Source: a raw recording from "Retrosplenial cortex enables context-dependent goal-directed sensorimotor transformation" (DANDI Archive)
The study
Thirsty head-fixed mice lick for water after a brief whisker deflection, rewarded in only one of two background noises; licking after a tone is always rewarded. The authors ask how context changes cortical activity from sensation to movement.

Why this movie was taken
One of many sessions combining imaging with a blue laser aimed at one site per trial, to excite inhibitory neurons (VGAT-ChR2, inferred). Left dorsal cortex through the skull; jRGECO1a, brighter means more population calcium; no single cells. One dF/F panel, -3.4% black to +7.4% white; anterior right, lateral up, midline at bottom; top right corner is outside the brain. Four 5 s trials are joined, so the picture jumps at 5, 10 and 15 s; 0.1 s per frame. Pink noise (whisker rewarded). 1 s: whisker, lick ~1.4 s, water; 6 s: whisker, lick ~6.3 s, water; both with laser off the left edge (control). 11 s: no stimulus, no lick response, laser at x 38%, y 60%. 16 s: tone, lick ~16.2 s, water, laser at x 27%, y 17%. Laser lasts 1 s. A bright spot under the laser is artefact; blood volume also alters brightness (uncorrected); other movements are unlisted.

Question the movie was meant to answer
Does cortical brightness change around stimulus, laser and licking, where and when, and does it differ between trials?

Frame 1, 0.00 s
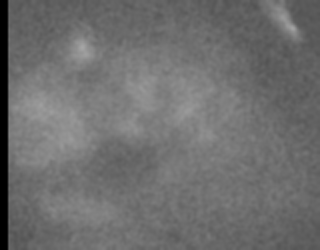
The system is the left dorsal cortex of a thirsty mouse listening to pink noise, the context in which a whisker deflection earns water. jRGECO1a sums calcium over thousands of neurons and their processes, so each patch reports the activity of a local population, with some contribution from blood volume. In mice generally, a deflection reaches barrel cortex through the thalamus within tens of milliseconds, then spreads to secondary somatosensory and whisker motor cortex; frontal and tongue-jaw motor areas engage as licking is prepared and executed. A tone enters through auditory cortex instead. Blue light should drive ChR2 in inhibitory neurons and so silence nearby excitatory cells, testing what a site contributes. In the first two trials the laser is parked off the cortex.

One second before the first whisker stimulus, the cortex is awake but without a coordinated response. Modest, patchy activity occupies posterior cortex (probably visual), central territory (probably somatosensory) and a strip near the posterior midline (probably retrosplenial), while frontal cortex is fairly uniform. A compact posterolateral focus lies near the expected auditory cortex; the ongoing noise might contribute, but one frame cannot show that. Such patchiness fits spontaneous activity or small unlisted movements, and is the reference for what follows.

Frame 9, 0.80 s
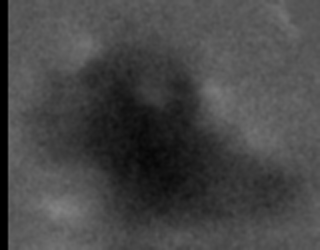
Before any stimulus, spontaneous activity drifts between areas, then central cortex drops abruptly. Posterior, probably visual, cortex grows more active to 0.3 s and is much quieter by 0.4 s; small foci then appear in central-lateral, probably somatosensory, cortex, and the posterior midline strip becomes active again.

Between 0.7 and 0.8 s, calcium signal falls by 2-3% across a broad territory from barrel and limb sensorimotor cortex toward the anteromedial, probably motor, areas. Posterior-medial and anterolateral cortex are largely spared. This precedes the whisker deflection, so it is not a sensory response. A coordinated pause in firing, as in the quiet phases of slow cortical fluctuations, could produce it, as could a change in movement or arousal. An illumination fault is unlikely, because neighbouring cortex and the field beyond the brain hold steady, and a mouse carrying a calcium-insensitive marker shows only small frame-to-frame changes at these sites. Blood volume should also change more slowly. The whisker input will therefore arrive in an unusually quiet cortex, and later brightening may include rebound.

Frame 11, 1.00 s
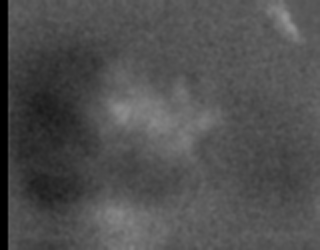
As the quiet state lifts, barrel cortex gains a focal burst of activity that is probably the whisker response. Central-lateral cortex had begun to recover by 0.9 s, before the deflection, while medial and anteromedial territory was still low. In the next 0.1 s, the frame in which the whisker is deflected, calcium signal climbs by a further 2.6% at the expected site of whisker somatosensory cortex, the steepest gain anywhere in the cortex. Anteromedial cortex partly recovers and the midline strip, probably retrosplenial, becomes active, whereas posterior, probably visual, cortex falls, including the medial patch spared at 0.8 s.

The focal site and timing fit thalamic whisker input reaching barrel cortex within tens of milliseconds. Because recovery was already under way, spontaneous rebound from the pause contributes and the two cannot be fully separated in one trial. The staggered return of the other areas fits a down-to-up fluctuation passing through connected populations, or a change in movement or arousal.

The signal growing at the anterolateral brain margin could reflect motion, but this is a guess.

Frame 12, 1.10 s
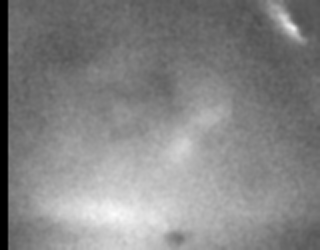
Within about 0.1 s of the whisker deflection, posterior-medial cortex switches from quiet to strongly active, about 0.3 s before the lick. The rise peaks along the posterior midline, probably retrosplenial cortex, part of which was already modestly active at 1.0 s. It spreads laterally into medial visual or parietal territory, into limb sensorimotor cortex and, more weakly, into anteromedial, probably motor, cortex. This is too fast to be mainly blood volume. It fits a wide arousal or orienting response to the deflection, added to the recovery already under way; a body or whisker movement could look the same.

Barrel cortex keeps its gain from 1.0 s and rises a little further, to about 2.3%, but it no longer stands out because surrounding cortex has overtaken it. A band of activity also follows the somatosensory-motor border. The order, barrel first and then wide medial cortex, is what a whisker input followed by a behavioural-state response would give.

The anterolateral margin signal has intensified and a small dark spot has appeared near the midline, so slight brain motion probably contributes.

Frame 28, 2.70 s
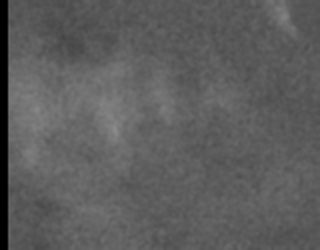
The frontal and limb response starts before the first lick, and activity then swings from posterior to frontal cortex as drinking begins. By 1.2 s, 0.2 s before the lick, limb sensorimotor cortex is near its maximum and tongue-jaw and other motor areas are strongly active, so preparation or an early body movement must contribute. A lateral focus in probable tongue-jaw somatosensory cortex dominates from 1.4 to 1.6 s, then limb cortex leads again at 1.9 s. The patch just behind its main focus probably belongs to the same population, divided by an overlying vessel.

Posterior, probably visual, cortex is not simply switched off. It dips below baseline at 1.5 s, rebounds at 1.6 s and dips again at 1.8 s, taking posterior-medial cortex with it, while the retrosplenial strip in front stays above baseline. Swings this fast are neuronal rather than vascular. In awake mice, bouts near 5 Hz occur jointly in visual and retrosplenial cortex [PMC12894671]; the frames are too sparse to give a frequency here.

Frontal activity has collapsed by 2.2 s as posterior cortex recovers. A brief lateral rise then spans auditory and barrel cortex at 2.3 s, and the limb focus, now in its posterior-medial, probably hindlimb, part, is gone by 2.7 s.

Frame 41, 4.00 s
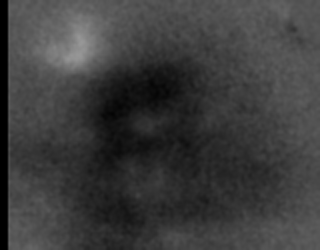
With drinking-related activity over and no listed stimulus, the cortex passes into a large spontaneous up-then-down fluctuation. At 3.1 s a focus rises in central-lateral, probably barrel, cortex, alongside broad posterior activity; by 3.4 s a second focus stands out in posterior, probably visual or parietal, cortex. Whisking or body movement could drive these, but none is listed.

Quiet overlaps with this activity. It begins centrally and near the midline by 3.2 s, deepens by 3.6 s and engulfs posterior cortex at 3.8 s. Posterior cortex then recovers fully for a single moment at 3.9 s, when the trough lies over central-lateral cortex, and dips again by 4.0 s as quiet also reaches anteromedial, probably motor, areas. The posterolateral focus, probably auditory cortex, strengthens meanwhile, so the quieting is not global.

Posterior cortex therefore alternates while the central trough builds, which fits coordinated pauses in firing, perhaps as arousal falls. Delayed blood volume may deepen the trough but cannot reverse within 0.1 s. Its resemblance to the 0.8 s drop supports a spontaneous origin for both.

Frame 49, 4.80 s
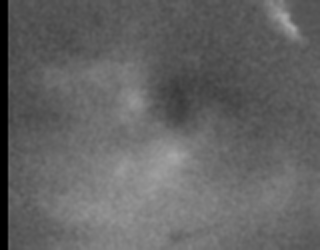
The cortex starts to recover, falls into a second and deeper trough, then returns to an active state, so the quiet phase is a repeating fluctuation rather than one pause. At 4.1 s a central strip, probably somatosensory, leads a partial recovery. By 4.2 s barrel cortex is quiet again, and at 4.3-4.4 s the trough reaches orofacial and anteromedial, probably motor, cortex, covering about a third of the dorsal surface, while the posterior midline, probably retrosplenial, stays near baseline. Quiet persists longest over posterior cortex at 4.5-4.6 s and has mostly lifted by 4.7 s. Barrel cortex falls, recovers and falls again within about 0.2 s, which fits rhythmic pauses in synchronized populations, probably during quiet wakefulness; blood volume is too slow to reverse like this.

By 4.8 s posterior-medial cortex is active, with a central-medial focus, probably limb sensorimotor, while a small central-lateral patch remains low. The brain-margin signal reappears with this rise, so movement or arousal probably ended the quiet state.

The probable auditory focus fades by 4.3 s, so steady noise alone is unlikely to drive it.

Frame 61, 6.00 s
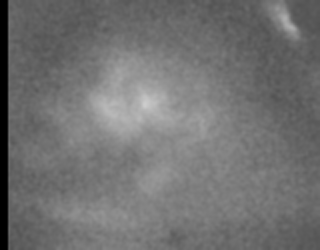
The second trial begins at 5.0 s, so the loss of posterior-medial activity there is a cut between trials, not a physiological change. Pre-stimulus cortex again has its own shifting activity. A central-lateral, probably somatosensory, population is active first while posterior-medial cortex is quiet. By 5.2 s activity extends toward anteromedial, probably motor, cortex; by 5.6 s it forms an arc that also reaches posterolateral cortex, then by 5.8 s it weakens centrally and leaves a focus behind this territory. Spontaneous fluctuation or unlisted whisking could produce this, without the deep trough that preceded the first deflection.

At 6.0 s barrel cortex rises sharply, by about 2.5% in 0.1 s, with two adjacent foci, a weaker central-medial patch and milder broad activation. This is probably the early whisker response: it appears in the stimulus frame, at the expected whisker site, and matches the 1.0 s gain in place and size. What differed in trial one was the trough it rose from, which left its peak lower. The brain-margin signal returns, so a movement could add to it.

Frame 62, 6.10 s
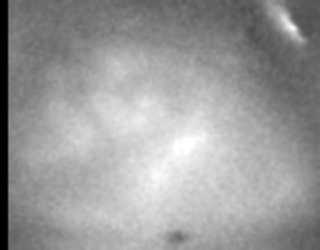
Within about 0.1 s of the second whisker deflection, activity spreads from central-lateral cortex to most of the dorsal cortex, about 0.2 s before the lick. The two foci in probable barrel cortex persist, but an elongated central-medial territory, probably limb sensorimotor cortex and its border with motor cortex, now overtakes them. Posterior and anteromedial populations rise too, whereas far lateral and anterolateral cortex remain low, so this is not a uniform illumination change. It is also too fast to be mainly blood volume.

In mice trained to lick after a whisker deflection, activity begins in primary whisker cortex and then reaches secondary whisker cortex, whisker motor areas and anterolateral motor cortex [PMC8285666], and this order fits that route plus arousal and early movement preparation. A body movement could contribute; the stronger brain-margin signal and returning midline dark spot suggest slight brain motion.

Trial one reached the same limb-centred pattern at 1.2 s, also about 0.2 s before its lick. Aligned to the lick, the two trials therefore agree; what trial one had in addition was a posterior-medial burst just beforehand, perhaps because it started from a trough.

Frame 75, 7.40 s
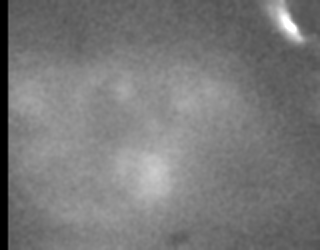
The second lick recruits the same frontal and limb sequence as the first, supporting a repeatable response to licking and drinking rather than a spontaneous fluctuation. The rise is complete by 6.2 s, just before the lick, with strong activity in probable orofacial somatosensory and limb sensorimotor cortex and across frontal motor areas. A posterior, probably visual, focus is also active until 6.3 s, and the barrel foci no longer stand out. By 6.5 s the orofacial population is at its peak and visual cortex has fallen to baseline. It hovers there, rising and dipping at intervals of 0.1-0.2 s, until 6.9 s. In trial one the posterior fall began before the lick, so its timing is less fixed than the frontal rise.

By 6.8 s the peak has returned to limb cortex. Frontal and orofacial activity falls steeply by 7.0 s and posterior cortex recovers by 7.2 s. Between 7.0 and 7.1 s the limb peak jumps about 0.7 mm toward the posterior-medial, probably hindlimb or trunk, representation and is weaker by 7.4 s; the midline landmark stays put, so this is a change of active population rather than brain motion. The order fits orofacial movement and feedback followed by postural adjustment during drinking, but water and whisker effects overlap. Posterior quieting might reflect reduced drive or inhibition.

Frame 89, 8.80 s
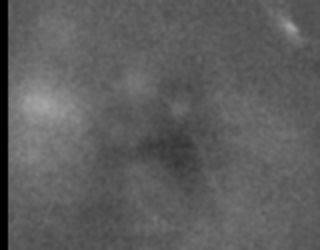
The limb-territory response is not finished at 7.4 s: it holds for a further 0.2-0.3 s and then dies away slowly. The population, probably hindlimb or trunk cortex, stays near 4-5% until 7.6 s while frontal cortex returns to near baseline, so it stands out more although it hardly grows. It halves by 7.9 s, lingers to 8.3 s and has almost gone by 8.6 s, outlasting its counterpart in trial one. At 8.0 s a second small focus appears just lateral to it, at the medial edge of probable barrel cortex. A continued postural adjustment or limb movement with its feedback fits better than licking itself, but no movement is listed.

As this drive fades, the cortex returns to spontaneous fluctuation, as it did after the first reward. Quiet starts in central-lateral cortex around 8.3 s and by 8.5-8.6 s spreads toward the posterior midline, bordered in front by an active band. By 8.8 s the deepest quiet occupies that band's territory, while a posterior, probably visual, focus strengthens. This forward shift within 0.2 s suggests a travelling pause in firing rather than slow blood volume. The weakening brain-margin signal suggests the animal is probably settling.

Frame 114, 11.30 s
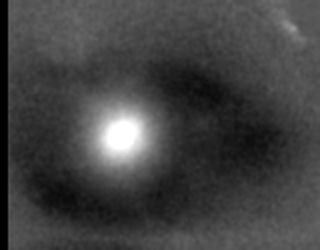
As the laser comes on, most of the dorsal cortex falls quiet within 0.1-0.2 s, consistent with ChR2-driven inhibitory neurons silencing excitatory cells. The fall begins at 11.0 s and by 11.1 s covers about a third of the surface; it eases briefly at 11.2 s and returns by 11.3 s in probable orofacial, anteromedial motor, visual and posterior-medial cortex, while far lateral cortex and the midline edge are largely spared. It is as wide as the trough at 4.4 s but not yet deeper. The spot under the beam, over probable parietal or trunk cortex behind and medial to barrel cortex, is artefact, because blue light switches jRGECO1a brighter without calcium [PMC13167472], so silencing there cannot be read. Such inactivation is known to spread beyond the light as coupled cortex loses excitatory input [PMC6892606]. The first step precedes the visible spot, so a spontaneous trough may contribute. However, another no-stimulus laser trial in this mouse falls, eases and falls on the same schedule, and a calcium-insensitive control shows no such fall and release.

Before this, trial two ended with the limb focus, silent at 8.8 s, returning at 9.2-9.7 s. In trial three, activity formed an arc around central-lateral cortex at 10.5 s, then concentrated in probable visual and auditory cortex by 10.7-10.9 s. With no stimulus, the absent lick says nothing about the laser's effect on behaviour.

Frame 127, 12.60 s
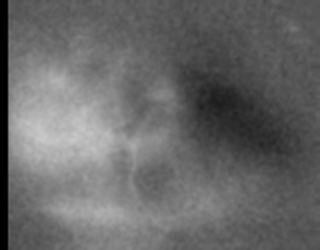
Sustained suppression deepens while the laser is on, then cortex is released within 0.2 s of its end at 12.0 s. Quiet strengthens from probable barrel to anteromedial motor cortex by 11.7 s. At 12.0 s it surrounds the beam and includes posterior cortex, while frontal cortex moves back toward baseline. Earlier spontaneous troughs were shorter and shallower, so this timing favours continued ChR2-driven inhibition plus lost excitatory input. The shrinking halo may also unmask quiet it had hidden; silencing directly under the spot remains unreadable.

By 12.2 s posterior, probably visual, cortex is above baseline, and it is stronger at 12.4 s. Populations released together from inhibition could rebound this way, though a visual response or spontaneous upswing is possible. Central-lateral cortex lags, recovering mostly by 12.6 s, when the posterior midline strip is active but a new trough occupies frontal, probably motor, cortex, perhaps a travelling pause. Recovery is too fast for blood volume alone; the thin vessel-like line near the beam site suggests that a vascular change or slight motion contributes locally.

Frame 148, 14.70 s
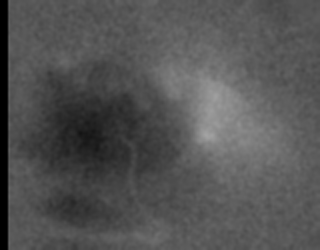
After the laser, the cortex returns to its own fluctuations, with anterior and posterior territories trading activity. At 12.7 s a compact population at the front of probable barrel cortex fires a strong burst, above 5%, that lasts a single frame beside the frontal trough. The posterior upswing I read as a possible rebound is largely gone by 13.0 s, when the trough has shifted toward central-medial cortex. Activity then rebuilds from a focus in probable orofacial somatosensory cortex at 13.3 s, and at 13.8 s most of the cortex steps up together. By 14.4 s an oblique band from this territory toward anteromedial, probably motor, cortex is active, much where the 12.6 s trough lay, while posterior, probably visual, cortex dips below baseline. With no listed stimulus, spontaneous slow fluctuation fits best, though movement could contribute at 13.8-14.0 s, when the brain-margin signal rises.

The vessel-like line near the former beam site strengthens to about 13.4 s, then fades by 14.8 s. This slow course suggests a vascular response, and a brighter line would fit less absorbing blood. A weaker bright line lay in the same place at 9.0-9.8 s, before any laser reached the cortex, so silencing may have strengthened an ordinary vascular fluctuation rather than created it.

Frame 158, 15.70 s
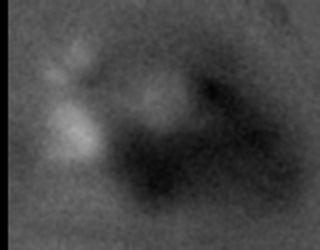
The fourth trial starts at 15.0 s, so the lifting of posterior quiet there is partly a cut; just before it, trough activity was still spreading from visual toward central-lateral cortex. In the new trial, frontal cortex falls silent in repeated steps while more posterior populations burst. Central activity grows by 15.2 s. Orofacial and anteromedial motor cortex drop at 15.3 s, recover partly at 15.4 s as activity concentrates in and behind barrel cortex, and drop again at 15.5 s as posterior, probably visual, cortex becomes active. At 15.6 s a compact population at the front of probable barrel cortex fires a strong burst, above 5%, and frontal cortex lifts again. By 15.7 s quiet covers frontal to limb sensorimotor territory, and only a fading remnant of the burst remains.

With the tone still to come and no laser on, this fits spontaneous, synchronized up and down states; it reverses too fast for blood volume. The alternation takes about 0.2 s, as fast as these frames can resolve, so the true rhythm may differ. Whisking could drive the burst, but none is listed. The quiet is narrower than the laser-period suppression: about a fifth of the surface is clearly low here, against two thirds at 12.0 s.

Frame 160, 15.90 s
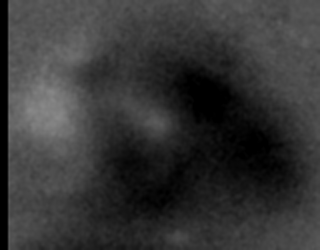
Just before the tone, probable barrel or nearby somatosensory cortex fires a second, weaker burst and falls quiet again. The population rises at 15.8 s, to about half the level of the 15.6 s burst, stretching toward limb cortex, but by 15.9 s only a small focus at its medial edge remains. Over the same 0.2 s, quiet deepens in anteromedial, probably motor, cortex and in the territory just in front of barrel cortex, reaching the display floor. A trough also reaches the posterior midline at 15.8 s and lifts from its most posterior part by 15.9 s, while retrosplenial cortex in front stays low and the active visual population shifts further back.

Two bursts about 0.2 s apart, set between frontal pauses, resemble the paired troughs of 4.0-4.5 s and fit synchronized fluctuation. Brief whisks could also cause them, but none is listed. Blood volume is too slow.

No laser or stimulus is on, so spontaneous quiet alone can locally reach the display floor. It is briefer and narrower than the trial-three suppression, which held about two thirds of the surface low, against less than half here. The tone will meet a largely silent frontal cortex, so any rise may include rebound.

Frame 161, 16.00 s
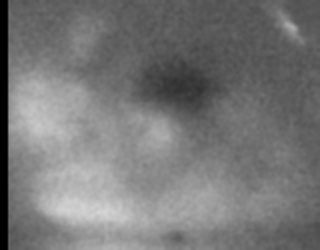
Much of the dorsal cortex leaves its pause within 0.1 s, just as the tone is due, in the largest single step of the movie, about 3% on average. The strongest rise runs along the posterior midline, probably retrosplenial and medial visual cortex. Lateral visual activity grows, anteromedial, probably motor, cortex rises from the display floor to above baseline, and the small central focus persists. A pocket around the front of probable barrel cortex stays quiet, so the release is uneven and not simply an illumination step; it is also too fast for blood volume.

The posterior-medial peak resembles that at 1.10 s after the whisker, favouring a shared arousal, orienting or movement response over a whisker-specific one. Spontaneous rebound is equally plausible, since tone onset may barely precede this frame. The returning brain-margin signal and midline dark spot suggest movement contributes.

A faint posterolateral rise lies at probable auditory cortex, which is also the laser target. It is elongated like the auditory patch seen before the laser at 10.7-10.9 s, and in trial three no laser spot was visible in the first frame, so auditory activity is more likely than laser light. It is weaker than the general rise, so it cannot be called tone-evoked.

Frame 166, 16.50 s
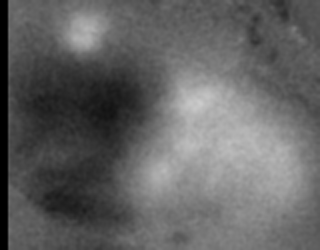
The tone trial recruits the same lick sequence as the whisker trials: wide early activation, then a swing from posterior to frontal cortex. At 16.1 s, before the lick, activity spans posterior-medial and central-medial, probably limb sensorimotor, cortex. As licking starts at 16.2 s, the limb focus peaks, a probable orofacial focus appears and frontal motor areas rise; the orofacial and frontal activity outlasts the lick to 16.5 s. Shared timing across cues points to movement and arousal rather than sensory modality.

Quiet is deeper in probable barrel cortex, medial to the beam, than around the earlier licks, falling steadily from 16.1 s. Posterior, probably visual, cortex holds a focus until 16.3 s and then dips sharply at 16.5 s, about as late as in trial two and no deeper than the dip at 1.5 s in trial one. The posterior dip therefore needs no laser on cortex, whereas the steady barrel decline could reflect ChR2-driven inhibition spreading from the beam; one trial cannot separate these.

The round laser spot is clear from 16.1 s and hides probable auditory cortex, so a sustained tone response is unreadable. The mouse still licked.

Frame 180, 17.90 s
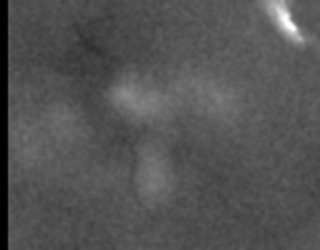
Drinking holds orofacial and frontal cortex active for longer than in earlier trials, before the peak passes again to limb cortex. The probable orofacial focus strengthens to a maximum at 17.1 s, 0.9 s after the lick, consistent with continued licking and its feedback. By 17.4 s frontal activity has collapsed and the central-medial, probably hindlimb, population dominates, as after both whisker-cued licks; it is weak by 17.9 s.

Posterior quiet comes and goes rather than persisting: visual and posterior-medial cortex are near baseline at 16.6-16.7 s with the laser still on, dip weakly at 16.8 s, recover, dip again at 17.0 s and are clearly active by 17.1 s. The alternation resembles that around the earlier licks and argues against steady laser inhibition as its sole cause; a cortical rhythm or lick-related drive probably contributes. The release as the laser ends, when barrel cortex also rises above baseline, resembles the trial-three rebound, but posterior cortex also recovered about this long after the second lick.

By 17.9 s small foci remain in probable barrel and visual cortex. Thin dark lines now cross the auditory and limb territories. A darkened vessel would fit more blood in it 1-2 s after strong activity, and the limb one also appeared about as long after the first two licks; the brain-margin flip shows that motion may contribute.

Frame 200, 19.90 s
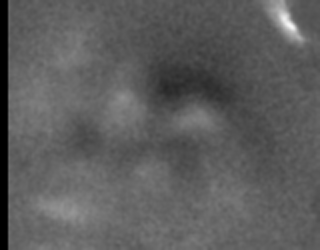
With drinking-related activity over, the cortex returns to spontaneous fluctuation, as after both earlier rewards. At 18.2 s visual cortex and an arc from probable barrel toward motor cortex are active. By 18.5 s quiet occupies the posterior midline, probably retrosplenial cortex, and lasts to 18.9 s, while barrel cortex bursts. At 19.1 s quiet takes in visual and barrel cortex; the posterior midline then recovers, and a milder central trough follows. The deepest quiet comes at 19.8 s, over orofacial and frontal motor cortex with a separate visual trough, after a short recovery at 19.7 s. By 19.9 s it persists mainly in front of barrel cortex. Synchronized pauses in changing populations fit best; movement could drive the bursts.

Probable auditory cortex is active at 19.5-19.6 s during this trough, as at 4.0 s, with no tone or laser. The vessel line over limb cortex stays dark until about 19.0 s, opposite in sign to the bright line after the trial-three laser. Its dark phase follows drinking in all three lick trials, so activity-related blood flow is the likelier cause, although motion may add.

Across trials, the lick-related frontal-to-limb sequence repeats; cue and laser effects remain hard to separate from ongoing fluctuation.

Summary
Dorsal cortex works here as coupled populations whose summed calcium signal swings with spontaneous state, whisker input, movement and reward-seeking. Between events, activity and quiet shift between areas within tenths of a second, with broad troughs at 0.8, 4.0-4.4 and 15.7-15.9 s and weaker ones at 8.8 and 19.8 s. In both whisker trials, barrel cortex rose first by about 2.5% (1.0, 6.0 s), followed within 0.1-0.2 s by posterior-medial and limb sensorimotor cortex (1.1-1.2, 6.1 s). Frontal and probable orofacial cortex became active just before or at each lick (1.2, 6.1-6.2, 16.1-16.2 s), while posterior cortex dipped and rebounded repeatedly (1.5-1.8, 6.5-6.9, 16.5-17.0 s). The peak then passed to probable hindlimb cortex (2.0-2.4, 7.1-7.6, 17.2-17.6 s), probably through posture and feedback during drinking. In the no-stimulus trial, quiet spread well beyond the laser from 11.0-11.1 s, covered two thirds of the surface by 12.0 s and lifted posteriorly by 12.2 s, consistent with recruited inhibition and lost excitatory input. The tone trial combined its laser with licking, which continued.

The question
Partly. Brightness changes at the whisker stimulus: barrel cortex gained similarly in both whisker trials, though in trial one it was already recovering from a trough. It changes around licking: the frontal-to-limb sequence repeats in all three lick trials, starting just before the first lick or as it begins, though preparation, licking, water and body movement overlap. The posterior dips vary more in timing. Trial three supports laser suppression (11.0-12.2 s): it was wider and longer than any spontaneous trough here, although trial four's trough (15.9 s) locally reached the same display floor. Another laser trial in this mouse follows the same course and a calcium-insensitive control does not. In trial four, licking confounds the laser effect and the laser hid auditory cortex. With one trial per laser site, one noise context and no rejected whisker stimulus, the movie cannot show context dependence.

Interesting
1. Quiet phases shift across awake cortex, sometimes repeating within about 0.2 s (4.0 and 4.2 s; 15.3, 15.5 and 15.7 s). They could be synchronized pauses in firing at low arousal. I am fairly sure they are neuronal, since a calcium-insensitive control varies much less, but less sure of cause and rhythm. Faster imaging or electrophysiology with pupil and face video would test this; sorting trials by prestimulus phase would show whether they shape whisker responses.

2. Posterior cortex dips repeatedly as frontal and orofacial cortex activate around each lick (1.5 and 1.8, 6.5 and 6.7, 16.5 and 17.0 s). Dips that reverse in 0.1 s are too fast for blood volume. They could be movement-related inhibition, lick-locked drive or the near-5 Hz bouts known jointly in visual and retrosplenial cortex [PMC12894671]. Raw-rate frames aligned to each tongue contact, with spontaneous and unrewarded licks, could separate these.

3. A posterolateral focus, probably auditory cortex, is active during central troughs (4.0, 19.5-19.6 s). It may fluctuate independently of sensorimotor cortex, perhaps sampling noise intermittently. It matches the expected atlas position, but confidence in its role is low. Tone mapping and comparing silence with both noises would test this.

